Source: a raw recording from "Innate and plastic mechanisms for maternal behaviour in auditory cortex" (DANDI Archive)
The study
Isolated mouse pups emit ultrasonic distress calls, and virgin females can come to retrieve them while co-housed with a mother and litter. The authors imaged calcium in excitatory or inhibitory neurons of the auditory cortex of female mice, playing pure tones, recorded pup calls and calls morphed to be faster or slower, to ask how much of the cortex's sensitivity to calls is innate and how experience and oxytocin shape it.

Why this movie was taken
It is one of many recordings made at baseline, at first retrieval and 24 h later. This C57BL/6 virgin, tested for retrieval every 12 h, was imaged 24 h after she first retrieved. Two-photon imaging in vivo of a calcium indicator (type not recorded) in inhibitory neurons; a cell brightens as calcium rises with firing. Prototypical pup calls (with the most common interval between syllables; j8a, js1 and j4a in the session name) were played, but sound times are not stored. One grey panel, 232 frames, 0.256 s apart, 0-59.14 s, cut from raw frames 67-300 of 1220. Running mean of 3 frames (0.8 s), light smoothing, fixed contrast, gamma 0.7, enlarged 1.5-fold; no motion or bleaching correction. Scale not recorded; the picture may be rotated or mirrored. The excerpt was not chosen for its content and may be uneventful.

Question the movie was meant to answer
Do inhibitory neurons change in brightness while prototypical pup calls are played, and if so which cells, when and by how much?

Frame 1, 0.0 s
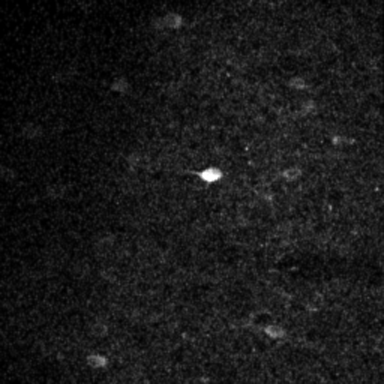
The inhibitory neurons of this virgin female's auditory cortex are sparse here, about a dozen faint somata scattered through neuropil, as expected when only interneurons, a minority of cortical cells, carry the calcium indicator. In auditory cortex generally, sound reaches such cells through thalamic and local excitatory input; spikes open voltage-gated calcium channels, and the GABA they release shapes the timing and gain of excitatory neurons. The subtypes here are unknown. The experiment asks whether pup calls at their most common rhythm recruit these cells one day after she first retrieved a pup, when inhibition may have been retuned by experience and oxytocin.

At this moment most of the population appears to be at low calcium. Several somata show a dim cytoplasmic rim around a darker nucleus, the usual look of an indicator kept out of the nucleus. One neuron differs sharply: its soma is filled and near the display ceiling, and a tapering process, probably a dendrite, leaves one end. It may be firing strongly, but high indicator expression or chronically raised calcium would look the same in one frame; a later fall in brightness would favour activity. Dark patches among the neuropil are probably blood vessels or unlabelled somata.

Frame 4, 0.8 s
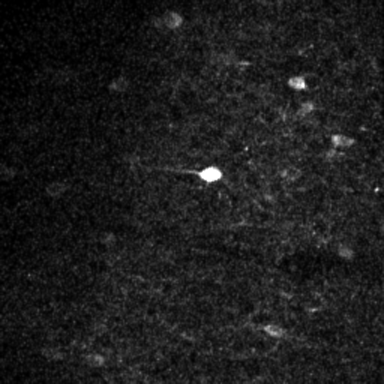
Several inhibitory neurons probably fire together here, although a small shift of the tissue may add to the change. A small round soma goes from a dim ring to a bright, filled cell within 0.8 s, gaining almost five-fold while its shape holds. The soma beside it, which I will call the upper candidate, doubles, the tapered neuron nearby more than doubles, and a soma on the far side of the vessel-like area gains about a third. The brightest cell spreads further into the display ceiling, its dendrite can be followed further, and the neuropil between cells rises by nearly a fifth. A burst of spikes could do this, with the running average smearing a sharper onset.

Some anatomy changes too, which argues for a little brain movement: the tapered neuron fills in from two spots, a soma appears beside the vessel-like area, and another far from this group fades. Cells rising together could share auditory or arousal input, or could enter focus together. The round soma is the strongest candidate because its outline is constant. Without sound times it cannot be tied to a pup call; a decay at constant outline would favour activity.

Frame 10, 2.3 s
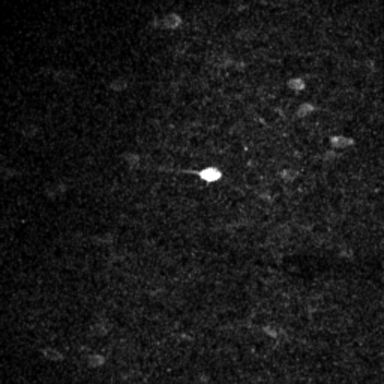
The small round interneuron is probably clearing calcium after a burst, since it dims at nearly constant outline. It peaks at about 1.0 s and by 2.3 s is below half of that, while its shape and position hold. Pumps and exchangers removing calcium, together with the indicator's own unbinding, would give a decay of this order. The soma beyond the vessel-like area also loses about half of its brightness, the tapered neuron about a quarter, and the upper candidate hardly changes, so these cells do not simply fade in step as one sheet leaving focus would.

A little movement still contributes. The soma beside the vessel-like area nearly vanishes and the brightest cell's outer dendrite fades, while a faint soma near that dendrite's far end becomes briefly clearer.

The brightest neuron's soma stays at the display ceiling, which favours high indicator expression or sustained calcium over a brief burst, though smaller fluctuations would be hidden. The round soma's transient fits a brief response, but nothing here says what triggered it.

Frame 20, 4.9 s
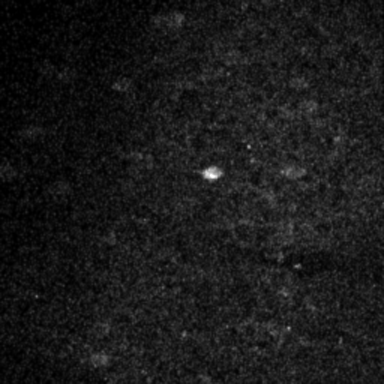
The imaged cortex is most likely sliding to a different depth, so this widespread dimming should not be read as silencing of the interneurons. The brightest neuron stays near the display ceiling until about 3.6 s, then drops below it by 4.9 s as its dendrite shrinks to a stub. I suggested at the start that such a fall would favour activity. Here it does not, because the tapered interneuron breaks into a small patch over the same period. The small round soma, which had already decayed to near its starting level by about 3.3 s, then almost disappears, with the steepest losses after about 4.1 s.

The neuron between the brightest and tapered cells does the opposite, widening from a small ring into a fuller oval, as if the plane now cuts a broader part of its soma. Bright specks appear by the vessel-like area, and the cells shift slightly sideways together. Calcium clearance ended before most of this loss, and the new set of profiles suggests the tissue has moved beyond its earlier position.

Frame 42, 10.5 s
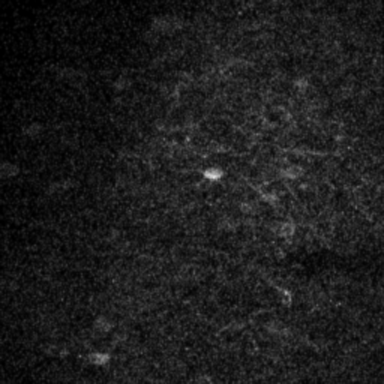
The imaged cortex appears to shift back and forth in depth, so this interval shows no clear inhibitory response. The brightest interneuron dims sharply by 5.9 s, regains its brightness and dendrite by 6.7 s, dips again near 7.4 s, recovers to the display ceiling by 8.2 s, then fades to its dimmest view at about 10.0 s before starting to return by 10.5 s. Its dips coincide with neurites coming into view elsewhere, including a diagonal one on its far side. By 10.5 s many more fine processes, probably dendrites and axons of labelled interneurons, cross the neuropil, suggesting a more extreme plane. A calcium fall would not reveal new neurites.

The neuron above the vessel-like area changes from a partial patch at 6.7 s to a clear ring at about 7.7 s, blurs, and is clear again around 10 s, so it is best seen when the brightest cell is worst seen. Calcium may have contributed, but its outline is unstable. Mouse breaths are usually fast enough to be largely averaged out, so slower body movements are likelier causes.

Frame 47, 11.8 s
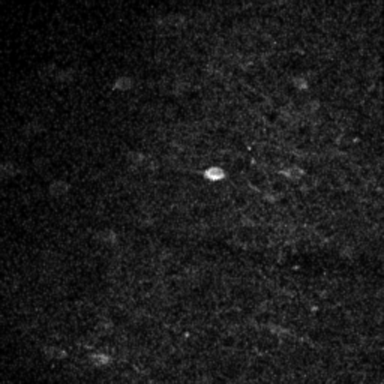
The imaged cortex is probably moving back through depth, gradually over about a second, so the brightest interneuron's recovery is not good evidence of a calcium rise. Its soma brightens mostly by 10.8 s, and by 11.3-11.8 s it is a fuller oval with a bright rim and a dimmer centre, while its dendrite lengthens again. The plane now probably cuts through the nucleus, where indicator is sparser. In other work, indicator-filled nuclei often mark overexpressing, unhealthy cells; the dimmer centre argues against that extreme, though not against high expression or sustained calcium.

Over the same second the fine neurites fade and the ring-shaped soma above the vessel-like area disappears. Faint somata emerge on the dendrite's side of the brightest cell, one from 10.8 s and another by about 11.3 s. The neighbour on its opposite side sharpens into a ring with a short process. Such exchange fits new tissue entering focus better than call-evoked recruitment, although calcium changes may be hidden within it.

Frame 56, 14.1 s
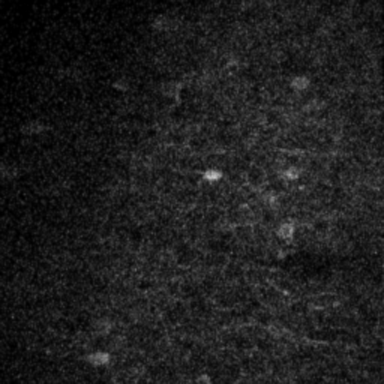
The cortex is probably sliding back toward the depth it occupied around 10.5 s, so the exchange of visible interneurons still gives no clear sign of a call response. The brightest neuron passes through an orderly series of views: its dim centre largely fills in by 12.8 s as its dendrite extends, then from 13.3 s its soma dims and narrows and the dendrite fades. The plane has probably left the nucleus, crossed the base of the dendrite and reached the cell's edge, which supports reading the dim centre as nucleus.

The ring-shaped neuron above the vessel-like area returns over the same second, emerging by 13.3 s and clear by 13.8 s, while fine neurites reappear below it. The brightest cell's opposite neighbour turns from a ring at 12.8 s into a smaller, brighter patch. A calcium rise could add to that brightness, but the changed outline favours a new cut through its soma.

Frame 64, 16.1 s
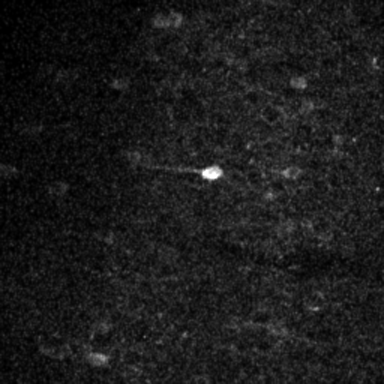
The opposite neighbour gives the best hint of a calcium rise here, while the cortex moves back through depth around it. It brightens from 14.1 s to a peak at about 15.4 s, reaching nearly twice its usual level, then fades by more than a third within the next 0.8 s as it opens from a patch into a dimmer ring. The fading could reflect a plane that has reached its nucleus, but the brightening is hard to explain that way alone. The neuropil is also about a quarter brighter at 14.3 s than just before, then declines, so local activity may have risen more widely.

The brightest interneuron's recovery is less informative. Its soma is still dim at 14.8 s, then brightens to the display ceiling by 15.9 s while its dendrite lengthens and a small dim centre reappears, so brightness and visible anatomy return together. The ring-shaped neuron above the vessel-like area fades, most fine neurites disappear, and a pair of adjoining somata emerges far from the vessel. Two somata that stay in view, one beyond the neighbour and one at the opposite edge of the field, gain only about 40 per cent before easing back. Shared recruitment is possible but unproven.

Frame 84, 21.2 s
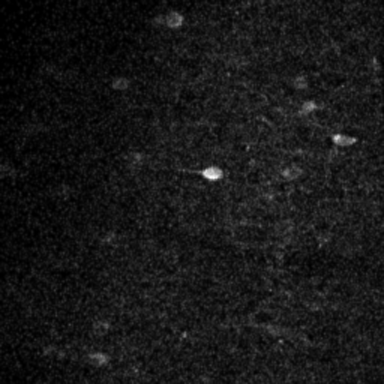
The cortex has largely settled in depth, and the tapered interneuron may be adding a real calcium rise to a small change of focus. It is only a faint patch until 16.9 s and a full soma by 17.9 s, so its first appearance is partly anatomical; the upper candidate brightens over the same step. These are probably the same two cells that brightened together at 0.8 s. After its outline is complete, however, the tapered soma gains another 40 per cent by 19.5 s, dips near 20.5 s to little more than half of that, and recovers, while the surrounding neuropil keeps much the same pattern. Shared input could recruit both cells, but a slow drift of a few micrometres cannot be excluded.

Elsewhere there is modest change. The brightest neuron briefly shows a second short process, clearest at 19.5 s. Its dendrite then fades and shortens without being lost, and its soma falls below the ceiling by 21.2 s. In the adjoining pair far from the vessel, one soma becomes a clear ring while its partner fades, which favours a slightly new plane.

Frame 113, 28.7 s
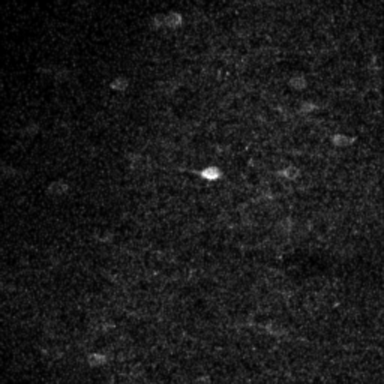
The cortex stays close to one depth, so the same interneurons can be followed, and several brighten together around 23 s. Between 22.5 and 23.6 s the brightest neuron's soma fills to the display ceiling, its dendrite becomes almost three times brighter, the tapered neuron gains nearly half, the small round soma almost doubles by about 23.1 s and the upper candidate rises by more than half. The neuropil hardly changes. Shared excitation of these cells is plausible; a small movement into better focus is the main alternative, because the brightest cell's dendrite also becomes visible over a greater length.

The tapered neuron then keeps much of its outline while falling to about a third of its peak by 28.7 s. Such a slow decline could follow a gradual fall in firing and calcium. Late in it, though, the cell's tip thins, its ring-shaped neighbour shows a process, the adjoining pair shows two rings, and another faint soma emerges beyond the brightest cell's dendrite, so a small drift in depth probably contributes.

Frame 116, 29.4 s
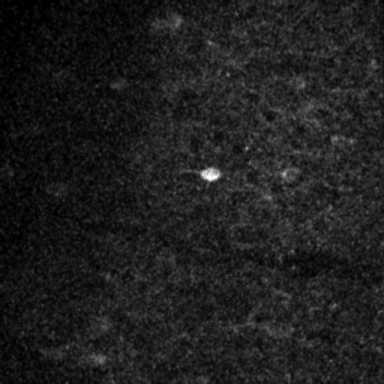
Activity in the neuropil is probably rising while a few interneurons slip slightly out of focus. Over about 0.7 s the felt of labelled dendrites and axons brightens by some 30 per cent across the upper half of the field and beyond, while the vessel-like area stays dark, so the whole picture is not simply being lit more strongly. Its pattern keeps much the same match to the steady views as before, unlike at 4.9 s. Many interneuron processes gaining calcium together, from shared synaptic drive or a change in arousal, would explain this best. Dark round profiles, probably unlabelled somata or small vessels, stand out against it.

The tapered neuron does the opposite. It loses its filled outline and breaks into two faint spots, the upper candidate almost dissolves and the adjoining pair blurs. Calcium clearance could dim a cell this fast but would not split its outline, so a small depth shift probably acts as well. The opposite neighbour becomes a broader ring with one bright edge. The brightest soma stays near the ceiling, with a short process on its flank by 29.2 s.

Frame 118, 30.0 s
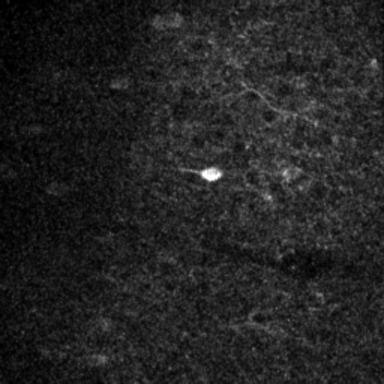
The neuropil's activity is probably peaking, and a long, thin neurite of a labelled interneuron lights up with it. The neurite is barely traceable at 29.4 s, half visible at 29.7 s and a continuous, forked process by 30.0 s, too fast for growth. Over the same 0.6 s the neuropil reaches about 60 per cent above its level at 28.7 s, while the vessel-like area stays dark and the overall tissue pattern still matches the preceding views. Calcium filling a dendritic branch during a burst of network activity explains this most simply, and the dark round profile beside the neurite stays in view.

A process this thin is also the kind of structure that a movement of a few micrometres can reveal, and the tapered neuron's last spots dissolve at the same time, so a small shift may share in it. The opposite neighbour brightens by about a third with its ring still recognisable, and the brightest soma and its main dendrite brighten together. A neuropil-wide rise with several cells gaining is what shared drive would look like, but without sound times a pup call cannot be named as its cause.

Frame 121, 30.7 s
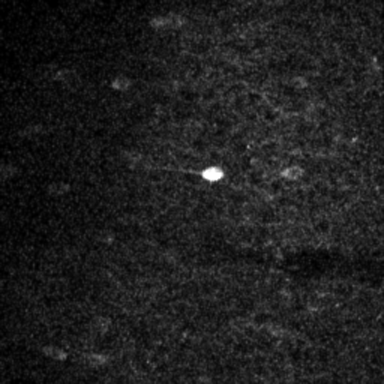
The burst in the neuropil is probably subsiding, and the long neurite dims with it. The neurite is brightest at about 30.2 s, fainter and broken by 30.5 s, and only a short trace by 30.7 s, losing nearly half of its brightness in half a second. The neuropil falls over the same steps but is still well above its level before 29 s. Calcium clearance would produce this staged decline across dendrites and axons; a small slide in depth could hasten the loss of so thin a process, and the curved neurite below the vessel-like area dissolves too.

The opposite neighbour follows a little later. It peaks at about 30.5 s, nearly double its level at 28.7 s, as a clear oval with a dimmer centre, probably its nucleus, then begins to fade. The lag fits a soma integrating calcium after the surrounding processes.

The brightest neuron's soma fills to the display ceiling, and its dendrite can be followed farther but is fainter near the soma. Calcium could still be rising in that soma, but the ceiling hides by how much.

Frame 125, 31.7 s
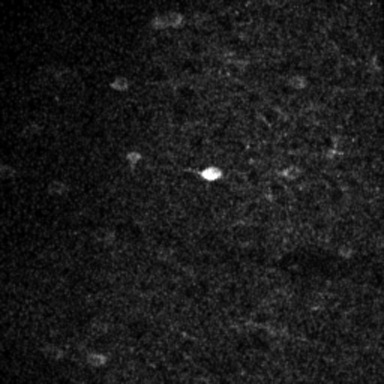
A small cap-shaped interneuron near the far end of the brightest cell's dendrite is probably firing. It is a faint smudge at 30.7 s, a small patch with a stalk by 31.2 s, and a distinct soma with a short process by 31.5-31.7 s, about three times brighter than a second earlier. In the similar views around 16 s it was less than half as bright, and over this second the surrounding neuropil keeps its pattern, so a calcium rise explains it better than focus alone. It comes after the neuropil peak near 30 s, but one such sequence cannot show that the two are linked.

The neuropil itself continues to fall back, and the opposite neighbour dims modestly, as expected if the shared rise is ending. Some small movement is still likely: the adjoining pair resolves into two rings, a round soma appears beside the vessel-like area by 31.7 s, the brightest neuron's dendrite loses its outer part as its soma dims slightly, and a branched patch sharpens beyond the opposite neighbour, probably an edge of the tapered neuron.

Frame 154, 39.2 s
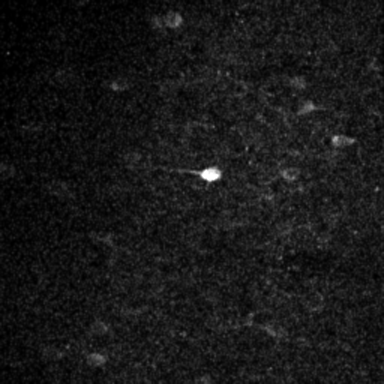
The cap-shaped interneuron completes what looks like a calcium transient. It peaks at about 32.3 s, holds most of that brightness until 33.0 s, loses half by about 33.8 s, flickers up slightly near 34.3 s, and by 35.3 s has fallen to about a quarter of its peak. Its outline changes little while it is bright, and the peak is more than three times anything it showed in similar earlier planes. A burst of spikes followed by clearance fits this well; whether a pup call drove it cannot be told.

The cortex otherwise stays near one depth with small drifts. Neurites near the vessel-like area stand out at 35.3 s, as the neuropil brightens briefly, then fade. The tapered interneuron is a faint blur at 35.3 s, a soma by 37.9 s and brighter and sharply tapered by 39.2 s, and the upper candidate emerges alongside it with a fine process. They brightened together near 0.8 and 17.9 s too, so shared input is possible, but their outlines change. The brightest soma shows its dimmer centre, probably nucleus, at 36.6 s, then fills by 37.9 s as its dendrite and a flank process strengthen; calcium may have added to this.

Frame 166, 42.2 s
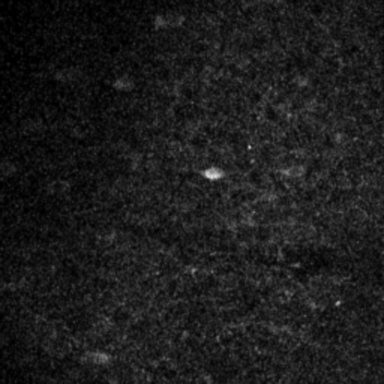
The cortex is probably slipping out of the plane it had reached by 39.2 s, so the staggered dimming of these interneurons does not show that they stopped firing. The tapered neuron and the upper candidate fade first, mostly between 39.7 and 40.7 s, leaving a small spot and almost nothing. The brightest soma stays at the ceiling until about 41.2 s, then dims and flattens by 42.2 s. Its dendrite shortens by 40.7 s, partly returns at 41.2 s and is then lost, which suggests an uneven slide rather than a smooth calcium decay.

Calcium clearance could contribute to each loss, but the opposite neighbour turns from a small ring into a wider, flatter profile while specks and fine neurites sharpen near the vessel-like area. This combination resembles 4.9 s and 10.5 s, so the tissue has probably revisited a similar depth. Both members of the adjoining pair also end faint, and no shared call response can be separated from the movement.

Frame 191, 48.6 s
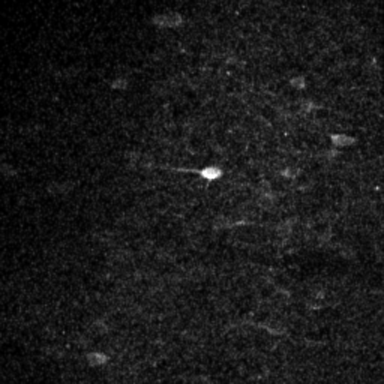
One interneuron gives the clearest calcium-like rise of this stretch, even though the cortex sits at a different depth for much of it. The soma at the far lower edge of the field climbs about four-fold from 42.2 s to a peak near 44.8 s, loses almost half of that within 0.8 s, rises again to a lower plateau around 46.1-46.8 s, and is close to its starting level by 48.6 s. Its outline is almost constant from 43.5 to 47.9 s, and at its peak it is about twice as bright as in the most similar earlier planes. Repeated bursts of spikes, each followed by calcium clearance, would produce two such peaks. No sound time shows whether a call drove them.

The other changes mostly report movement. The brightest soma reaches its faintest view near 43.5 s, becomes a fuller oval by 44.3 s, stays below the ceiling through 47.6 s and fills to it by 48.6 s. Over that last second its dendrite strengthens, its flank process returns, and the tapered neuron, absent until then, reappears whole while the opposite neighbour shrinks to a patch. The curved neurite beyond the vessel-like area is sharpest at 46.6 s, so the plane also drifted during the lingering.

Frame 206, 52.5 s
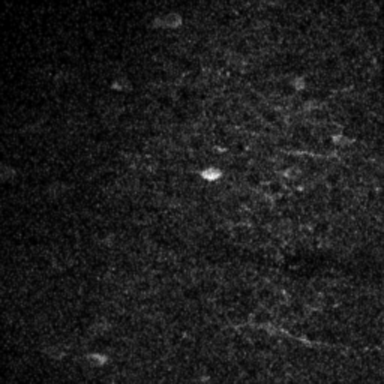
The small round soma beyond the upper candidate probably gains calcium late in this interval, before the tissue moves. From 50.7 to 51.7 s its rim roughly doubles in brightness with a similar outline, ending well above its level before the dip, while the brightest neuron stays intact. Drift could contribute, since the tapered neuron and the brightest cell's dendrite dip near 50.7 s and recover with it. One cell's gain, without sound times, is not a demonstrated call response.

Until 51.7 s the cortex drifts only slowly: the brightest soma stays at the ceiling, the curved neurite beyond the vessel-like area lengthens by 51.2 s, and the brightest cell's flank process fades. By 52.5 s the brightest cell has lost its dendrite and dimmed, the tapered neuron is a partial patch, and a long neurite has appeared below it, far too quickly for growth. A brief slip in depth explains these together. The neuropil also brightens by about a quarter over that last second, so a burst of activity in fine processes may be mixed in, as near 30 s.

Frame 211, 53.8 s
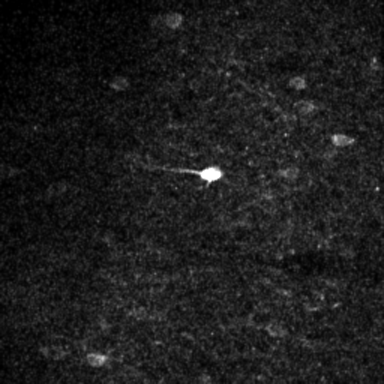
The cortex has probably slipped back to the plane it held before 52 s, and the brightest interneuron may be adding a calcium rise to the recovered focus. Almost all of the change falls between 52.7 and 53.5 s, after which the view steadies. At 53.0 s the cell's returning dendrite, already thin but long, coexists with the fading neurite below the tapered neuron; the running average would blend two planes this way, so the true slip may be faster.

By 53.5 s the brightest soma is at the display ceiling with its flank process restored, and the tapered neuron is whole. The dendrite ends about 40 per cent brighter than in any earlier view of closely similar tissue, which refocusing alone would not predict, so calcium in this cell may well have risen; the soma's share is hidden by the ceiling. The upper candidate emerges, and the small round soma gains about 40 per cent from 52.7 s before easing back, while the long neurite beyond the vessel-like area breaks up.

Shared excitation could brighten these somata, but would not remove neurites elsewhere. The opposite neighbour becomes smoother, not clearly brighter, so any shared recruitment is selective and remains unproven.

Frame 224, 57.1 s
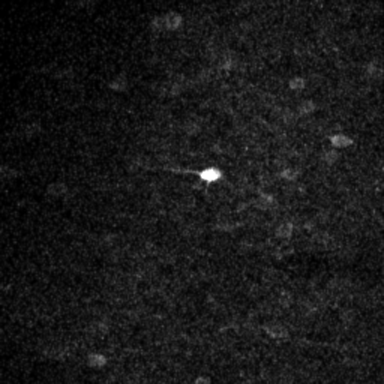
Several interneurons probably dim and brighten together here at nearly constant depth, the best sign of shared activity in this interval. The brightest cell's dendrite falls to less than half by 54.8 s and doubles again by 56.1 s. The small round soma dips at 54.3 s and peaks at 55.3-55.6 s about two-thirds higher; the upper candidate and the tapered neuron follow, each gaining more than half. Meanwhile the neuropil keeps an unusually steady pattern until about 56.6 s, and the opposite neighbour and the adjoining pair barely change. A shared synaptic or arousal-related drive to a subset of inhibitory cells would fit. Small focus changes remain possible, because the round soma alternates between a ring with a darker centre, probably nucleus, and a fuller disc.

The ending is different. By 57.1 s the tapered neuron is dimmer and broader, the dendrite is shorter, the fine neurites near the round soma are gone, a ring-shaped soma emerges above the vessel-like area and the adjoining pair shows two rings. Calcium clearance may add to that dimming, but would not bring new somata into view, so the cortex is probably drifting again. The brightest soma stays at the display ceiling throughout, so any fluctuation in its calcium remains hidden.

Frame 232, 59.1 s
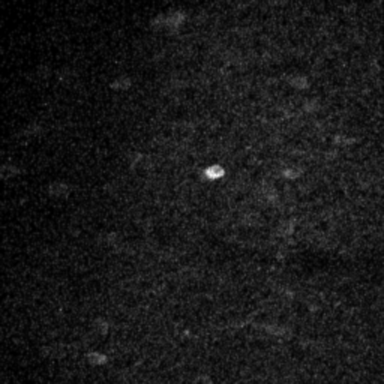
The cortex probably slides through depth in two stages, so these interneurons' losses do not show that they fell silent. By 58.1 s the tapered neuron has shrunk to a spot and the brightest cell's dendrite has shortened, while a long neurite emerges beyond the vessel-like area, too fast for growth, and then fades. The brightest soma stays at the display ceiling until 58.4 s. By 58.9 s it is a bright rim around a dimmer centre, probably nucleus, and by 59.1 s its dendrite is gone and it has shifted slightly. A calcium fall could also bring the soma below the ceiling and unmask its nucleus, but would not explain the shift or the passing neurite.

The opposite neighbour turns from a ring into a patch, while the soma at the far lower edge changes little. These last two seconds add no separable rise. The earlier ones that kept their outlines still lack a cause: sound times would be needed to ask whether calls drove them, and an activity-independent marker to track depth.

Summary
Inhibitory neurons of auditory cortex receive thalamic and local excitation. Their spikes admit calcium, and the GABA they release shapes the gain and timing of neighbouring excitatory cells. Here the labelled cells are sparse and mostly dim, around one very bright neuron.

Two processes are mixed over 59 s. The cortex slides in depth, most clearly at about 4-15, 42-47 and 57-59 s, when somata and neurites exchange and the brightest cell dims together with its dendrite. Between these, at about 16-41, 48-52 and 53-57 s, the neuropil keeps much the same pattern, with smaller shifts.

On top of this, single interneurons brighten and decay at nearly constant outline. A small round soma rises almost five-fold and peaks at 1.0 s, with a lower soma alongside. The opposite neighbour peaks at 15.4 s, a cap-shaped soma at 32.3 s, and the far lower soma at 44.8 s with a second, lower peak. Near 30 s the neuropil brightens by about 60 per cent within 1.3 s and a long neurite lights up, both fading within about a second.

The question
The movie answers in part. Some inhibitory neurons do change in brightness, and at their peaks these cells were roughly two to four times brighter than in the most similar views of the tissue at other times, which movement does not readily explain. The strongest cases are the round soma (0.3-3 s), the cap-shaped soma (31-35 s) and the far lower soma (43-48 s); the neighbour at 15.4 s is weaker because its outline changed. Each peaks at a different time, so there is no single response shared by the population.

Whether pup calls drove any of them cannot be told, because sound times are missing. The brightest soma often sits at the display ceiling, so its changes cannot be sized. Depth is judged only from the tissue's own appearance, so calcium remains the likelier reading rather than a proven one.

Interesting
1. One neuron remains far brighter than its neighbours, with a dimmer, probably nuclear centre in some planes. It could fire persistently, express more indicator or belong to a different subtype. The contrast is certain, its cause unknown. A co-expressed inert marker, targeted electrical recording and later subtype staining could separate these.

2. The neuropil rise near 30 s spread widely while the vessel-like area stayed dark, and a cap-shaped neuron brightened after it. It could be sound-evoked or part of a brief change in arousal. In other mice, spontaneous and tone-triggered whisker twitches come with small body movements and alter auditory cortical activity [PMC13326863], so movement and activity may share a cause. Face, body and pupil video with sound times would test it.

3. The brightest cell's dendrite, the tapered neuron, the upper candidate and the round soma rose together near 23 s and again at 55-56 s. Shared input is plausible, especially at 55-56 s when the neuropil pattern was steadiest; a similar depth is the main alternative. Fine processes change brightness with shifts of a few micrometres far more than somata do [PMC7318612]. Fast volumetric imaging with an inert marker would show whether their calcium covaries at fixed depth.

